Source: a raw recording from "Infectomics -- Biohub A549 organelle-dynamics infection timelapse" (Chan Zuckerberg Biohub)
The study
Live A549 human lung adenocarcinoma cells carrying a fluorescent organelle reporter are imaged over time on Mantis, a label-free and light-sheet microscope, uninfected or with Zika or dengue virus. With this marker, 12 uninfected and 12 dengue fields are listed.

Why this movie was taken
It is one of many fields collected to follow organelles during infection, not chosen for what it shows. Dengue virus was given at MOI 5. Top panel: fluorescence, green = TOMM20 (mitochondria), magenta = mCherry viral infection sensor. From general knowledge, not the record, such sensors are anchored in the endoplasmic reticulum and move into the nucleus once cut by the viral protease. Bottom panel: label-free phase of the same field, one plane. 50 frames, 28 min apart, 4.5 to 27.37 h after infection (taking the archive's hours post perturbation as the first frame); 0.189 µm per pixel. Fluorescence is a projection that may not span the cells' whole depth, shown with fixed contrast and gamma 0.7; the brightest parts can saturate. Bleaching, drift and focus are uncorrected. Fields of one well may overlap.

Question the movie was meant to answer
Do the mitochondria, the sensor signal and the cells' appearance change over this period, and if so, when and in which cells?

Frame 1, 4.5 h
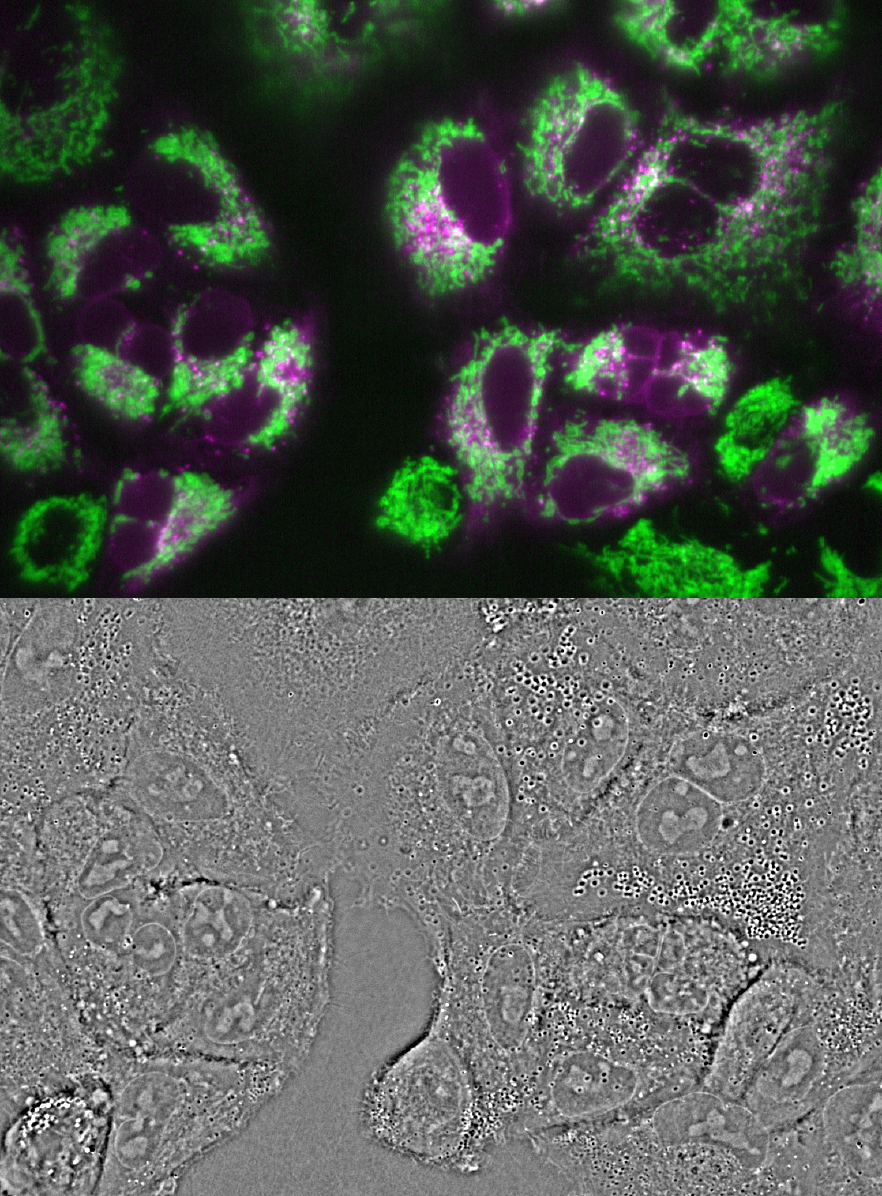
These A549 lung epithelial cells are about 4.5 h into dengue exposure, and most look like healthy, spread epithelium with no clear sign yet of viral protease activity. TOMM20, a receptor of the outer-membrane import machinery, outlines mitochondria as short threads and branched tubules packed around or to one side of each nucleus. In other work, dengue copies its RNA on remodelled ER membranes, its NS2B3 protease cuts host proteins, including mitofusins, and mitochondria have been reported to either elongate or fragment.

The sensor should sit on the ER until cleaved, then collect in the nucleus. Here it forms cytoplasmic puncta among the mitochondria, perhaps endolysosomes or aggregates, over a faint haze that already includes many nuclei. That weak nuclear signal is therefore a baseline; only a clear rise would suggest cleavage. A few cells, including the compact one at the edge of the gap, have bright TOMM20 but almost no sensor, so they cannot report infection this way.

Phase shows intact nuclei with prominent nucleoli, closely paired nuclei in some cells, and refractile granules, probably lipid droplets, crowding the cytoplasm of several. One granular, rounded-up cell beside the lower-left cluster may be stressed or loosely attached, but this early it cannot be blamed on virus.

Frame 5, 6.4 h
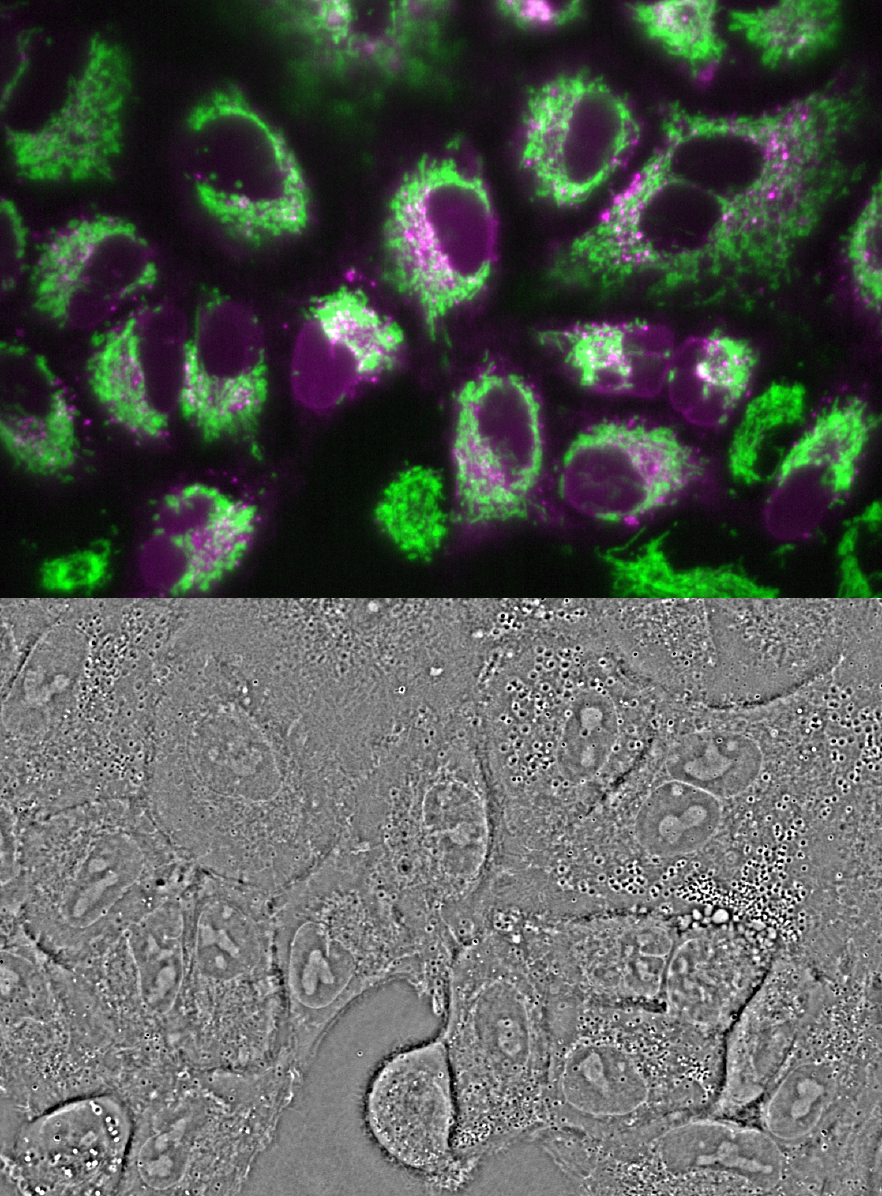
The epithelium is rearranging by migration more than it is showing infection. The cell at the free edge of the left cluster pushes out from about 5.4 h and by 6.4 h has bridged the upper part of the gap to meet the opposite cells. Its mitochondria gather into a dense cap on the side it is moving toward, leaving the nucleus behind; such placement may supply ATP near the front, though squeezing by the nucleus could also produce it.

That cell's nuclear sensor signal also rises modestly from about 5.0 h, roughly doubling by 6.4 h, and a nucleus at the lower right brightens slightly. Early cleavage is possible, but thickness or focus changes as cells move could explain it, so I would wait for a sustained rise. Mitochondria elsewhere remain threads and short tubules, with no general fragmentation.

The granular cell at the lower left already puts out large rounded blebs at 5.4 h, stretches out by 5.9 h and is smooth-edged again at 6.4 h. Its mitochondria leave their ring around the nucleus and pack to one side. The blebs are therefore retracted at first, which suggests bursts of cortical contraction in a stressed cell rather than completed death.

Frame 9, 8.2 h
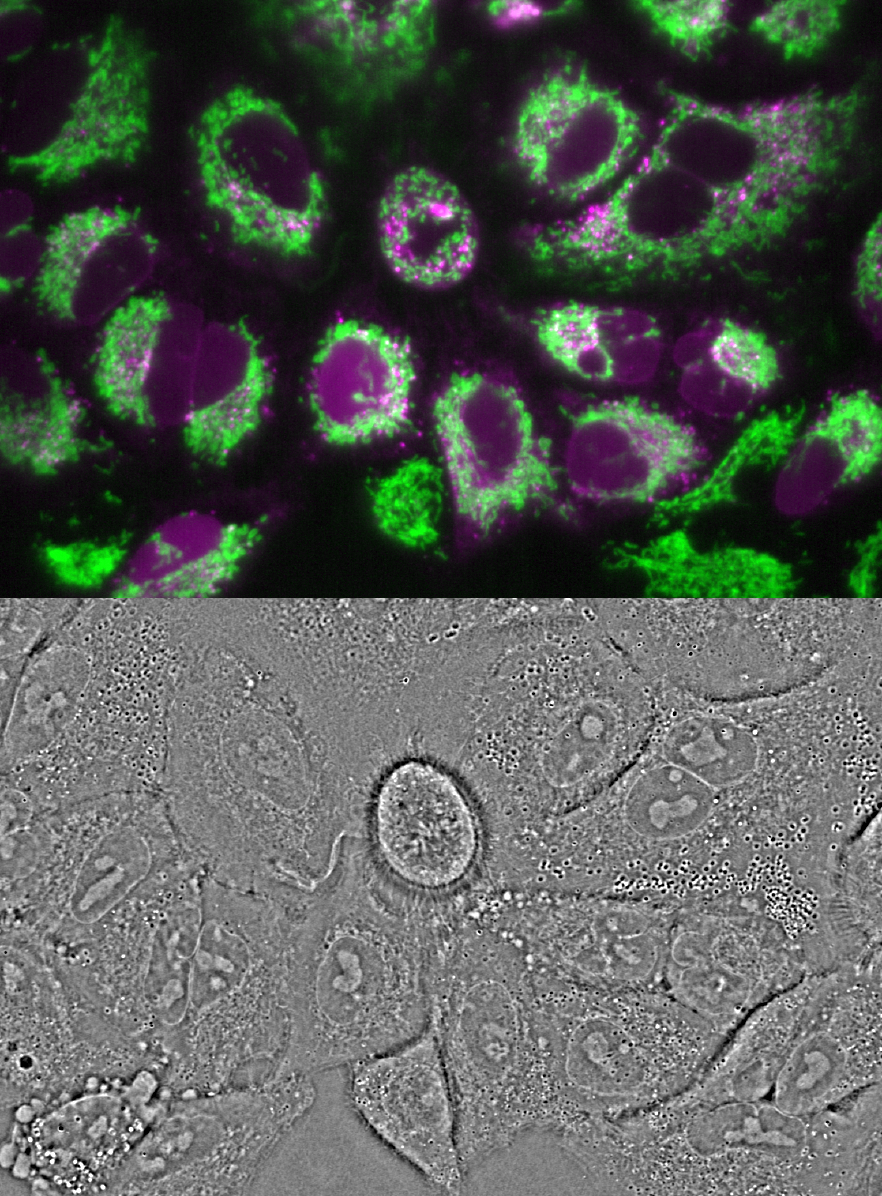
The cell above the former gap enters mitosis. Its nucleus swells and rounds by 7.8 h; by 8.2 h the cell has balled up on retraction fibres, its nuclear outline is gone and the nuclear sensor signal has dispersed, as expected when the envelope breaks down. Its mitochondria, still threads at 7.8 h, are now short pieces ringing a dark centre, probably the chromosomes. In other cells, CDK1 activates the fission factor Drp1 at mitosis so that mitochondria can be shared between daughters, so this fragmentation need not be viral.

The bridging cell's nucleus moves back among its mitochondria, dissolving the cap, which fits migration. Its nuclear sensor signal keeps climbing, to about 1.7 times its 6.4 h level and three times its starting level. There is no sharp step, but a rise sustained for nearly 4 h while the cell changes position makes a passing focus effect less likely and early cleavage more plausible.

The granular lower-left cell blebs again from 6.8 h and now keeps its blebs, which favours lasting injury or early death. It is nearly sensor-negative, so the cause is open. Mitochondria elsewhere remain tubular.

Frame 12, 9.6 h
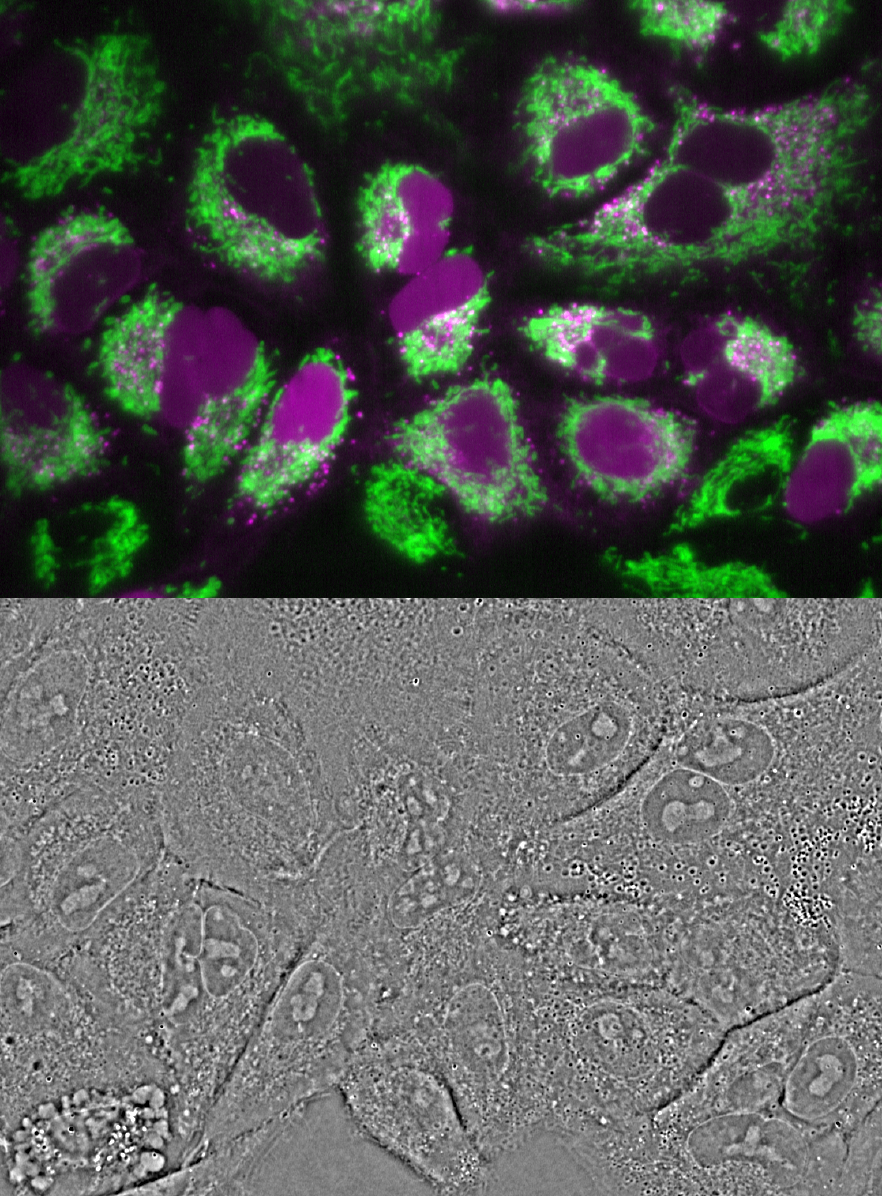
The mitotic cell completes division quickly: by 8.7 h two daughters have separated, each with sensor puncta clustered near its middle, probably vesicles gathered around the centrosome. By 9.2 h their nuclei have reformed and taken up sensor, so nuclear import has resumed. Mitochondria pass to both daughters, lengthen into short tubules and settle beside each nucleus by 9.6 h, while the cells flatten and show several small nucleoli. This recovery supports ordinary mitotic fission over viral damage. Packing into small nuclei may add to the daughters' brightness, but uninfected daughters in the same experiment keep nuclei dimmer than their cytoplasm, so cleaved sensor is the likelier source here.

The bridging cell's nuclear sensor keeps climbing as it elongates, and the paired nuclei to its left brighten modestly from 9.2 h, while the upper binucleate cell stays dim. The sensor-filled, mitochondria-free area of the cells doubles between 8.2 and 9.6 h. This timing fits a similar ER-anchored reporter, which began entering nuclei about 8 h after dengue infection and did not do so in mock cells [PMC9640912].

The blebbing cell's TOMM20 reopens into a ring of tubules around a dark space, probably its nucleus, so its injury has not yet dismantled the network.

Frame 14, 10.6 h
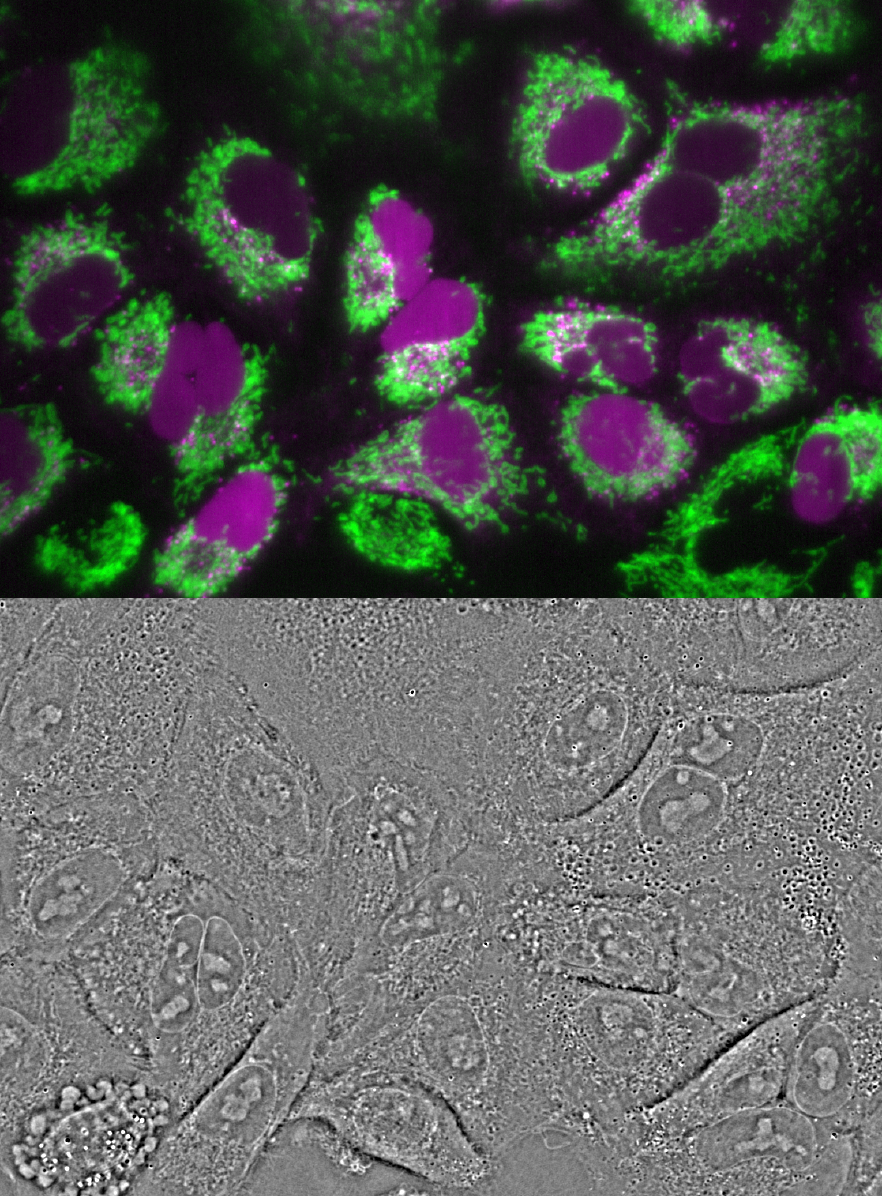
The epithelium is still mostly migrating, with the mitochondria placed according to each cell's movement. The bridging cell travels back down the flank of the paired-nuclei cell toward the open gap, its main mitochondrial mass ahead of the nucleus and a few tubules trailing at 10.1 h. This repeats the earlier leading-side cap and favours polarised transport over chance squeezing. The neighbouring cell on the gap's other side draws its mitochondria into a tapered process by 10.6 h, and the sensor-poor edge cell reorients along the free edge. Their mitochondria remain tubular, so nothing here suggests virus-driven fragmentation.

The bridging cell's nuclear sensor stays high but stops climbing. Modest brightening in the round nucleus at lower centre and the single cell beside the upper binucleate one, whose own nuclei stay dim, fits uneven early cleavage but could reflect thickness or focus. The daughters' nuclei stay bright as they settle, so the signal outlasts nuclear re-formation.

The blebbing cell rounds further, and its TOMM20 ring contracts to a crescent, consistent with worsening injury.

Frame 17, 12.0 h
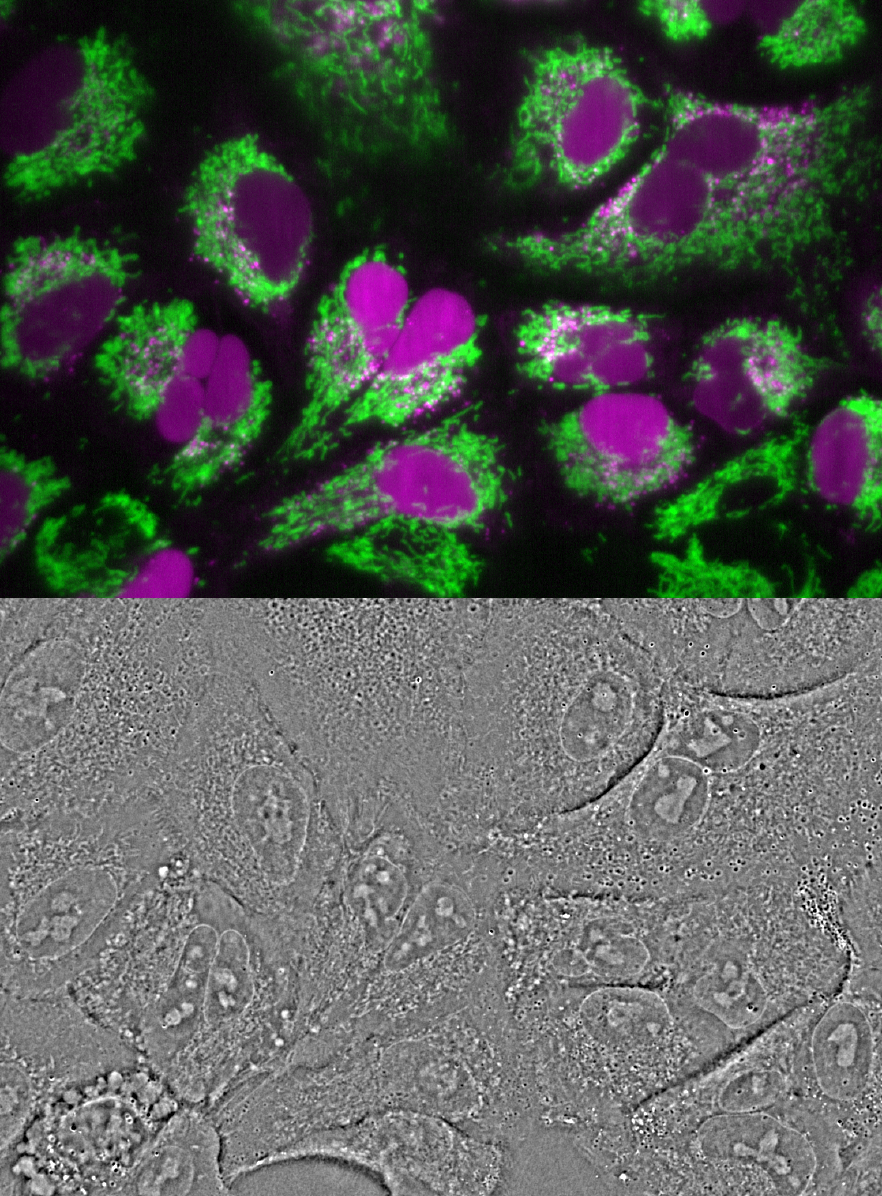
The daughters are polarising toward the open space at the lower left. Each gathers mitochondria on that side of its nucleus, and threads line up in narrow processes by 11.5-12.0 h. The neighbour below does the same, so tubules probably follow microtubules into advancing or anchoring extensions. The bridging cell moves partly out of view, while the sensor-poor edge cell spreads along the concave free edge and its compact mitochondria open into longer threads. I see no general fragmentation.

Nuclear sensor strengthens in the daughters, this lower neighbour and the round nucleus to its right, while several upper-left nuclei stay dim. The daughters' signal, still bright about 3 h after division, makes nuclear re-formation alone a weaker explanation and favours early protease cleavage in a subset. The binucleate cell also brightens slightly, but a focus change by 12.0 h could contribute.

The blebbing cell's TOMM20 crescent reopens into a broad ring from 11.0 h. I read its contraction as worsening injury; it now looks reversible, though blebs persist.

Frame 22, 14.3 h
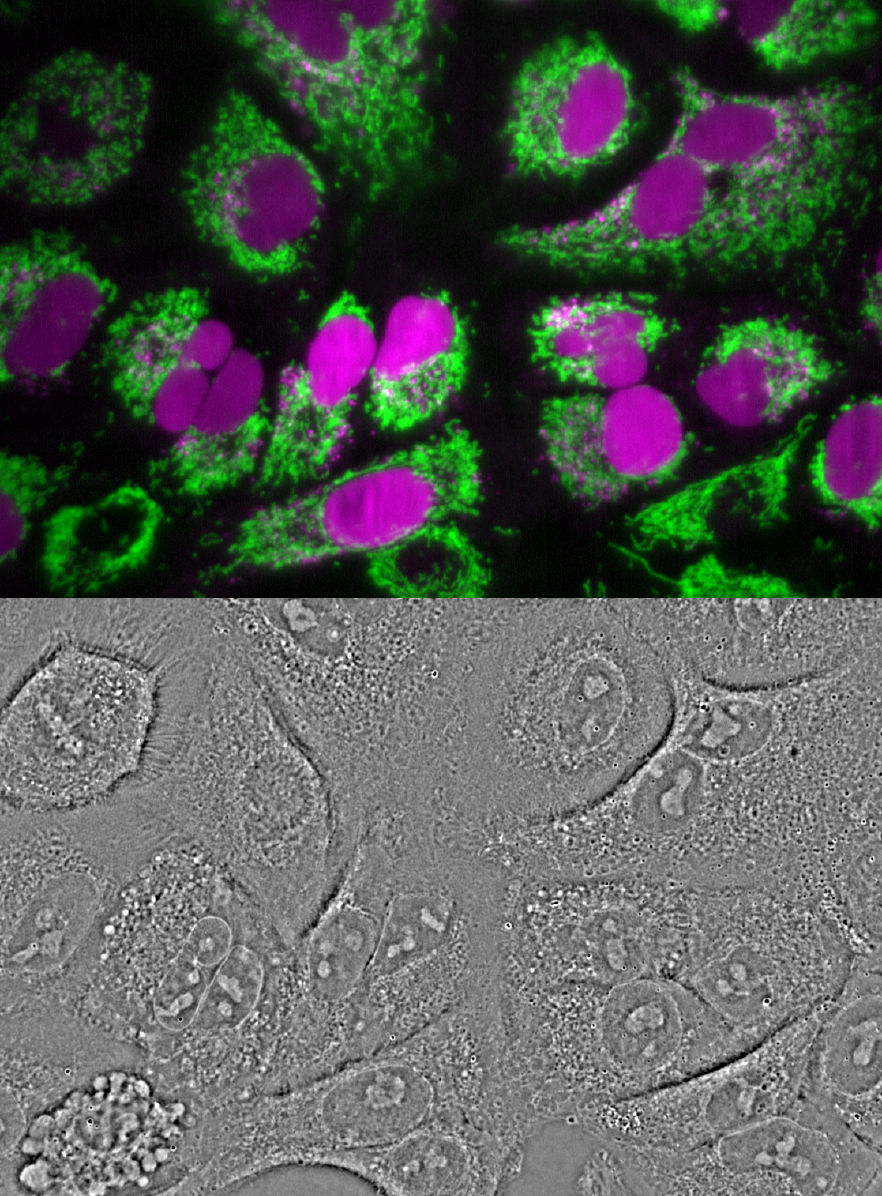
Another cell, at the upper left, enters mitosis. Its nucleus still holds dim sensor at 13.8 h, but by 14.3 h the cell has rounded on retraction fibres, the nuclear signal has dispersed, and a ragged central bar in phase is probably chromosomes congressing. Its mitochondria become scattered short pieces, as in the earlier division, so this again fits mitotic fission.

Nuclear sensor rises gradually in the lower neighbour and the round nucleus, and now also in the binucleate cell and the mid-left cell. The binucleate cell's nuclei roughly double between 12.0 and 14.3 h while its cytoplasmic puncta fade, which would fit release into the nucleus. The spread weakens my "subset" reading: protease activity is probably reaching most sensor-bearing cells, at different times. A general build-up of reporter is unlikely, because uninfected fields over the same hours show no comparable rise and their nuclei stay dimmer than the cytoplasm.

The daughters draw apart and shorten their processes from about 13.4 h, their mitochondria still tubular. The blebbing cell compacts again and its TOMM20 ring narrows, so its injury persists without network collapse.

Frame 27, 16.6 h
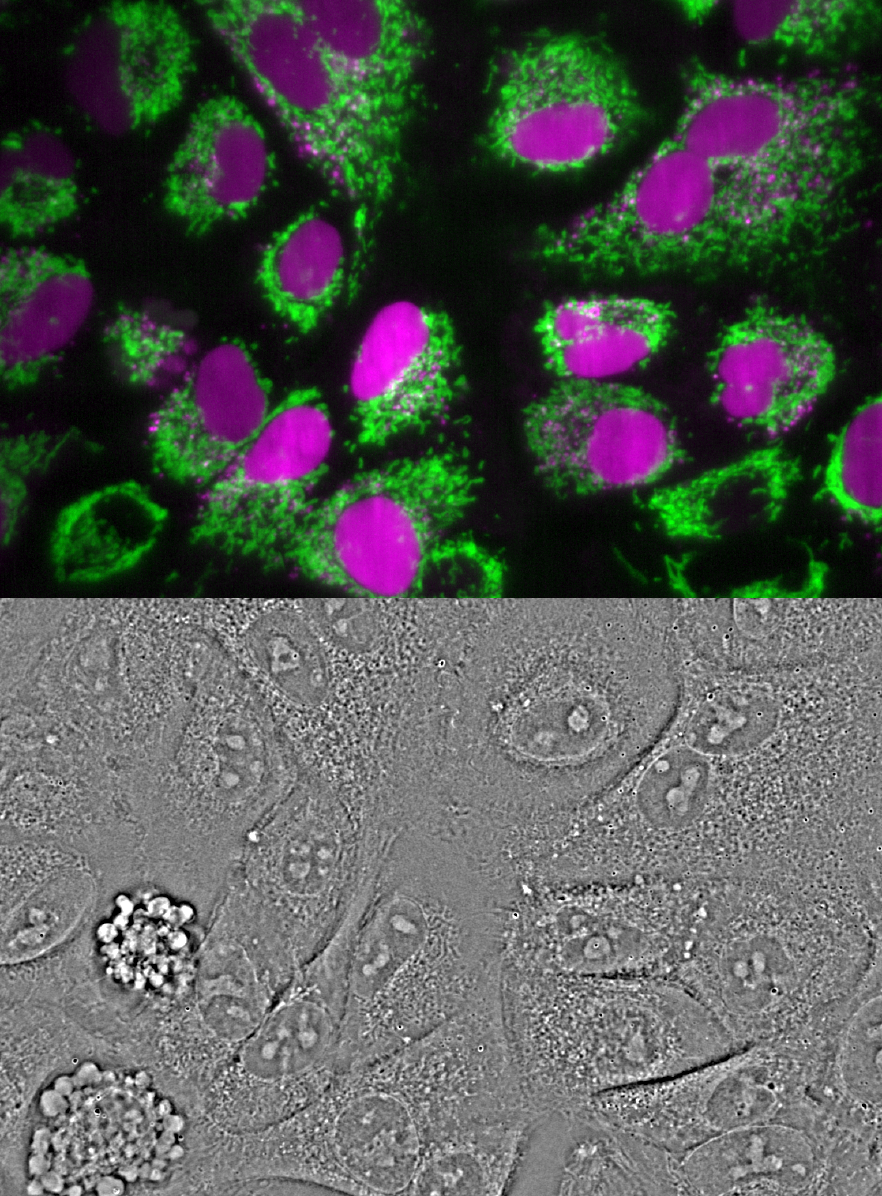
One cell dies while others still divide. The granular binucleate cell on the left keeps tubular mitochondria and sensor-filled nuclei through 16.2 h, although refractile beads appear along its margin from about 15.2 h. By 16.6 h it has collapsed into a blebbing ball, its mitochondria a small clump and its nuclear sensor gone, while the adjoining cell survives. So abrupt a collapse fits apoptosis, perhaps with secondary lysis. Its nuclei never had the brightest sensor, so viral cause is unproven. The cell with clustered sensor puncta right of centre gains similar beads and a brighter nucleus, perhaps an early warning. The older blebbing cell keeps its TOMM20 ring.

The upper-left mitotic cell has divided by 14.8 h. Its neighbour rounds up then and by 15.2 h has formed two daughters, apparently still bridged by a midbody; mitochondria fragment, then lengthen again. At 16.6 h all four new nuclei are much dimmer than the first pair's, but that pair is 8 h old. At the same age, about 1.5 h, the neighbour's daughters nearly match it: one is as bright and the other about two-thirds as bright. What sets the first pair apart is that its nuclear sensor went on to double, which fits continuing cleavage better than division itself.

